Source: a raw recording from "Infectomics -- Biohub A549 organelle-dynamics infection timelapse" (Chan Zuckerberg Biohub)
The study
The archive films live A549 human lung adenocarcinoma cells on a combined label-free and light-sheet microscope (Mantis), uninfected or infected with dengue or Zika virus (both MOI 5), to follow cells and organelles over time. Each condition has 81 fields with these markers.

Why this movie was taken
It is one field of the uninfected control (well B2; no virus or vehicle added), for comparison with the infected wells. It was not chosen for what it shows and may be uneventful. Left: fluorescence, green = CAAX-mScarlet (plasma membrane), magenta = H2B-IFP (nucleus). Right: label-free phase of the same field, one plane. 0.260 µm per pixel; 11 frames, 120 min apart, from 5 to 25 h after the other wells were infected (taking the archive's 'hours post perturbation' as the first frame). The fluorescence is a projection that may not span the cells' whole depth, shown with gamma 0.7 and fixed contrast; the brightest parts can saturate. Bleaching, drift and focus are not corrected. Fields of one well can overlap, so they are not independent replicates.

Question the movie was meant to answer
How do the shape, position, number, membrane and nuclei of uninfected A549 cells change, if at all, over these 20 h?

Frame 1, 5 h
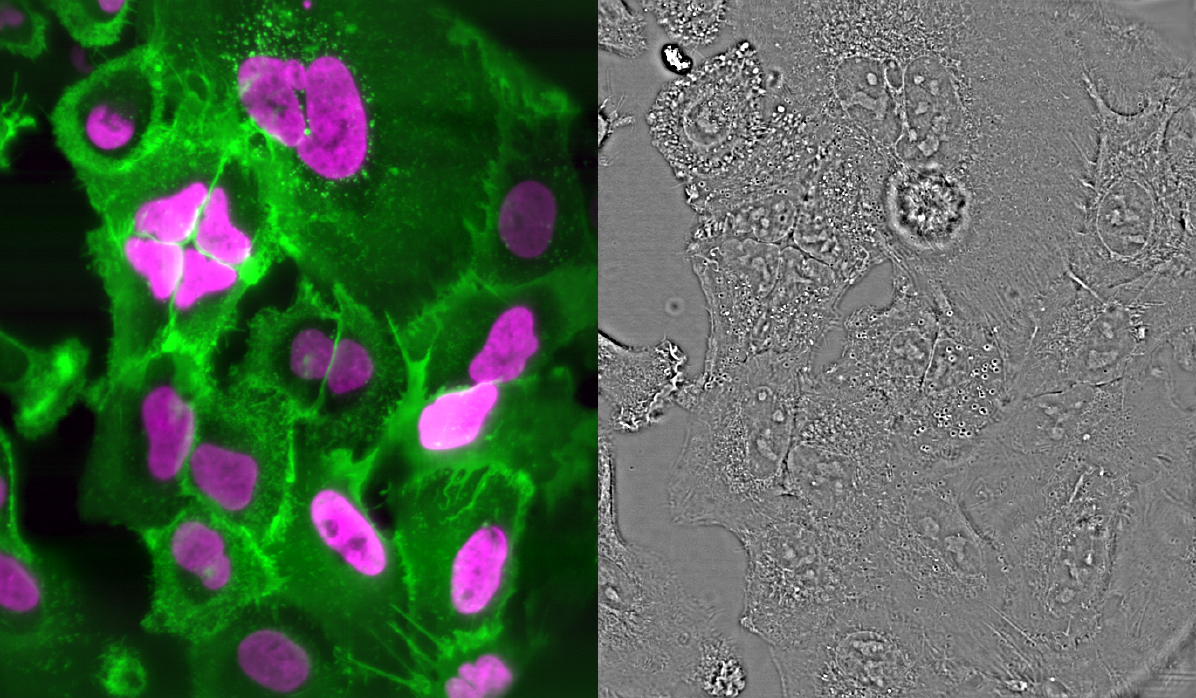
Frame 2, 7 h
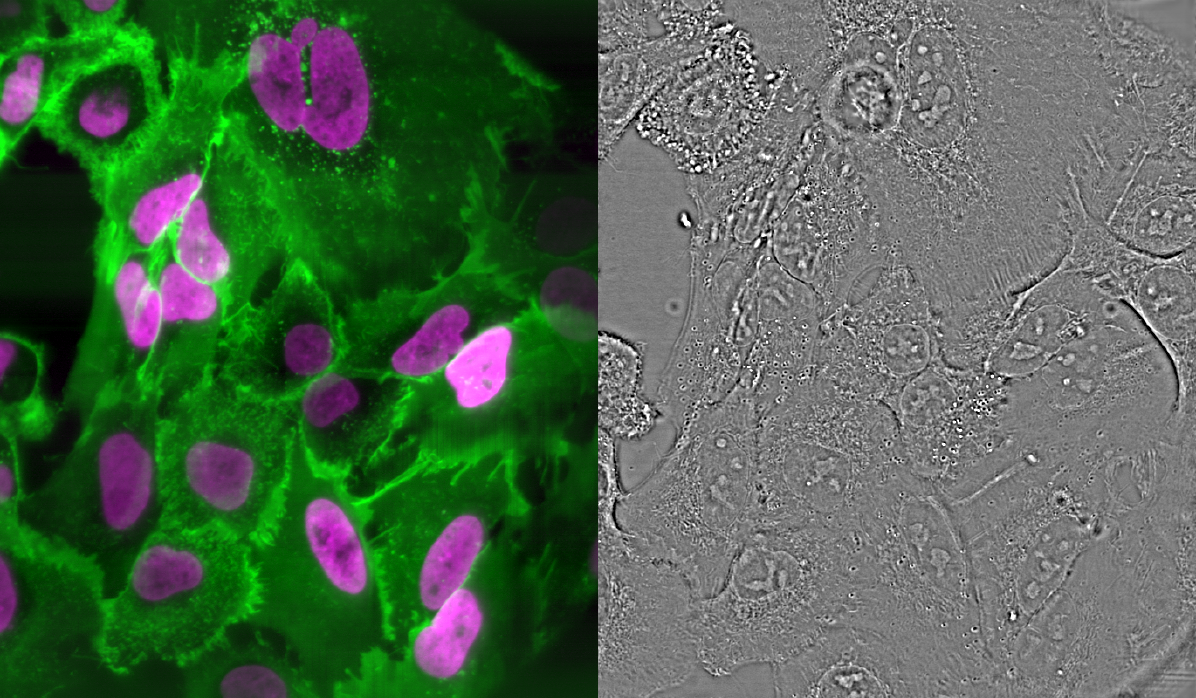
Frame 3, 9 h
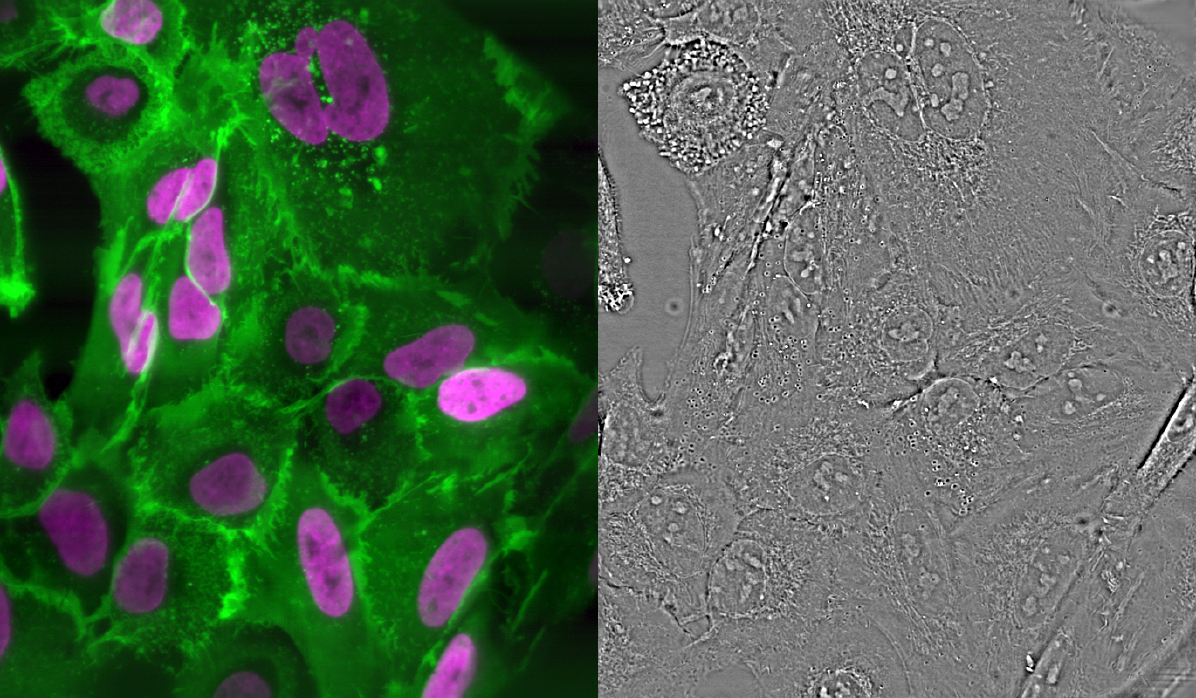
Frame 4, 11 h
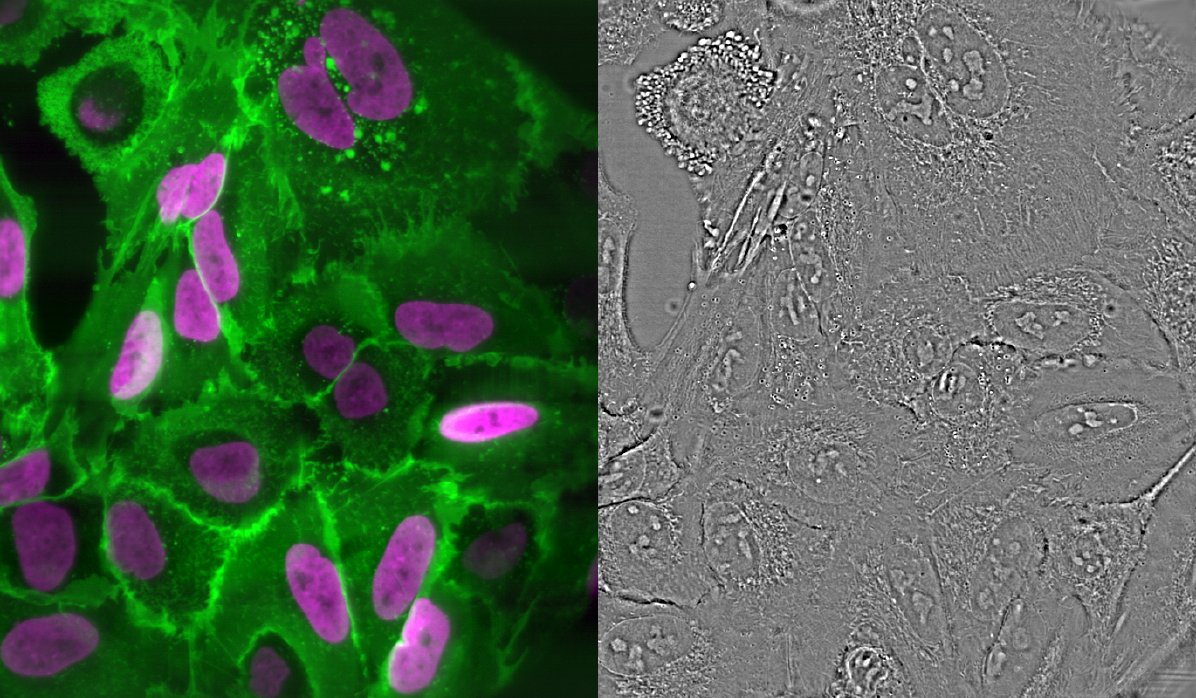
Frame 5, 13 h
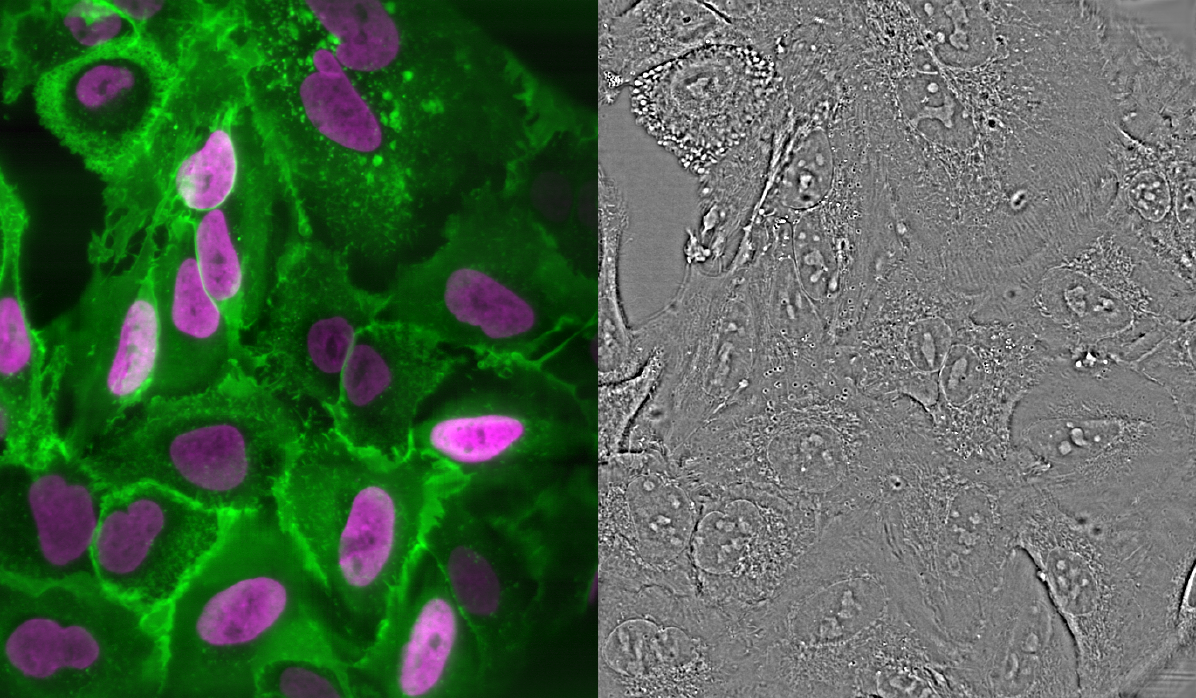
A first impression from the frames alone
Divisions fall among H2B-dim cells, and no H2B-bright cell visibly divides in 20 h. Frames: every mitosis or inferred division (17, 19, 21, 23 and 25 h) is in a cell that had dim or moderate H2B beforehand. The file nuclei, the brightest nucleus, the once-tapered nucleus and the bright lower-right nucleus stay smooth and undivided while they can be followed. Inference: high H2B-IFP may mark slow-cycling or stressed cells, burden the cell, or sensitise it to illumination. Alternatively, quiescent cells may accumulate stable histone reporter that dividing cells dilute. If real, selecting bright cells for tracking would bias the control. Numbers are small, and lineages near the border are uncertain.

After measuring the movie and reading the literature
Bright-nucleus cells divide too; dim bias unproven
In one control field all five cells clearly seen dividing had a dim or average nuclear label, but 2 of 10 divisions in four other fields of the same well were in very bright nuclei, and the remaining tilt toward dimmer cells appears in label concentration but not reliably in total label per nucleus.

What could not be run comes first: tracking all 81 fields, a lower light dose, and a cell-cycle reporter. The cause of any link is therefore untested. The test the reader proposed, integrated label, came out against a reliable link in the data available.

In this control field the description is right: 5 of 5 clear divisions were in dim or average nuclei, while the brightest nucleus and the file stayed undivided. But if brightness had no effect, none of five would fall in the brightest quarter about one time in four.

Four more fields of the same well gave ten further clear divisions, and two contradict the rule. In field 000006 a nucleus that was mostly saturated at 5 h is in prophase at 11 h and is two lobed daughters by 13 h, each with about half the parent's signal. In field 005007 a nucleus at the 88th percentile becomes two small nuclei joined by a green process. Clear mitoses in the brightest nuclei were the reader's own refutation.

A graded tilt remains. By mean label, 11 of 15 parents lie in the lower half of their frame (p = 0.12), and 13 of 15 once fragments and border nuclei are removed (p = 0.007). By integrated label the counts are 6 and 10 of 15 (p = 0.44 and 0.30). The brightest quarter does not differ significantly on either measure. A one-sided rank test agrees: the mean is skewed, and the total is skewed only among nuclei above 2500 px (p = 0.04).

The projection could contribute, because a spread late-cycle nucleus can look dimmer, and dividing nuclei are large for their frames. Two measurements go against this as the whole answer: larger nuclei are not dimmer overall, and the mean tilt persists among large nuclei. Saturation blurs ranks at 5 h, and bleaching prevents comparison of levels across time.

On mechanism, a bright cell can divide under this illumination; a slower rate is not excluded. The two bright non-dividers measured lose mean signal, though bleaching could conceal accumulation. H2B follows the membrane reporter in three fields and weakly or less steadily in two. The file begins as a tight cluster of four, perhaps recent sisters; this is inferred.

The record is silent and has no paper. The nearest paper opened shows H2B label kept by infrequently dividing cells after expression is switched off; leaky expression defeats that reading. I found no paper testing constitutive H2B level against division in A549.

The rule does not hold beyond this field. The tilt rests on 15 unblinded events from one well, with uncorrected p values.

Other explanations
1. Bright H2B, or transgene load, goes with slower cycling. For: the tilt by mean; H2B follows CAAX around the nucleus in main, 008002 and 005007 (Spearman 0.56-0.82; 0.61 falling to 0.23 in 006008 and 0.47 falling to 0.18 in 000006), so brightness is partly a whole-cell property (expression or thickness). Against: bright cells divide; no difference in the top quartile (p = 0.38); no reliable tilt in total signal. About 25% as a graded link; cause unknown.
2. Non-dividers accumulate stable reporter, dividers dilute it. For: division halves the total. Against: two measured bright non-dividers lose mean signal (0.94 to 0.59, 0.71 to 0.45); bleaching could hide accumulation, and history before 5 h is unseen. About 10%.
3. Light damage selective for bright cells. Against: a saturated nucleus divides after exposure. No dose comparison. About 5%.
4. Bright cells at 5 h are recent daughters not yet due to divide (the file starts as a four-nucleus cluster; 000006 has bright paired sisters). Inferred, untested.
These overlap and do not sum to one.

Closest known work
Nearest: PMC3404087 (opened, passages): induced H2B-GFP pulse-chase; infrequently dividing cells keep label. Same: bright H2B marks slow cyclers. Differs: expression is switched off for the chase; none is described here.
PMC2408727 (opened, passages): leaky H2B-GFP made retention uninterpretable. Same caution; mouse blood stem cells.
PMC12151482 (opened, passages): model of a stable protein diluted by growth that inhibits growth when high. Same link; theory only.
PMC10620154 (opened, passages): light dose prolongs mitosis in RPE1 H2B cells; low expressers were sorted. Differs: tests light, not expression level.
PMC6039982 (abstract only): A549 lineage tracking under a toxin; abstract does not mention H2B level.
PMC6123973 (abstract only): live DNA content with a dye.
Left as new: only a possible graded link between constitutive H2B level and division in A549, not established here.

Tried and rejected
First segmentation over-split large nuclei and missed some beside bright ones; redone, with exclusions as a check. An apparent bright division in 005007 at 13-15 h was rejected because the total roughly doubled, 2132 to 1936 + 2173. Five uncertain divisions were left out; adding them gives quartiles 8, 7, 3, 2 by mean and 1, 7, 7, 5 by total. Two possible events at the main field's left border were not scored. Not run: a forward-tracked regression on first-frame signal in all 81 fields, local density, blinded scoring, infected wells. Not possible here: lower light, EdU or FUCCI.

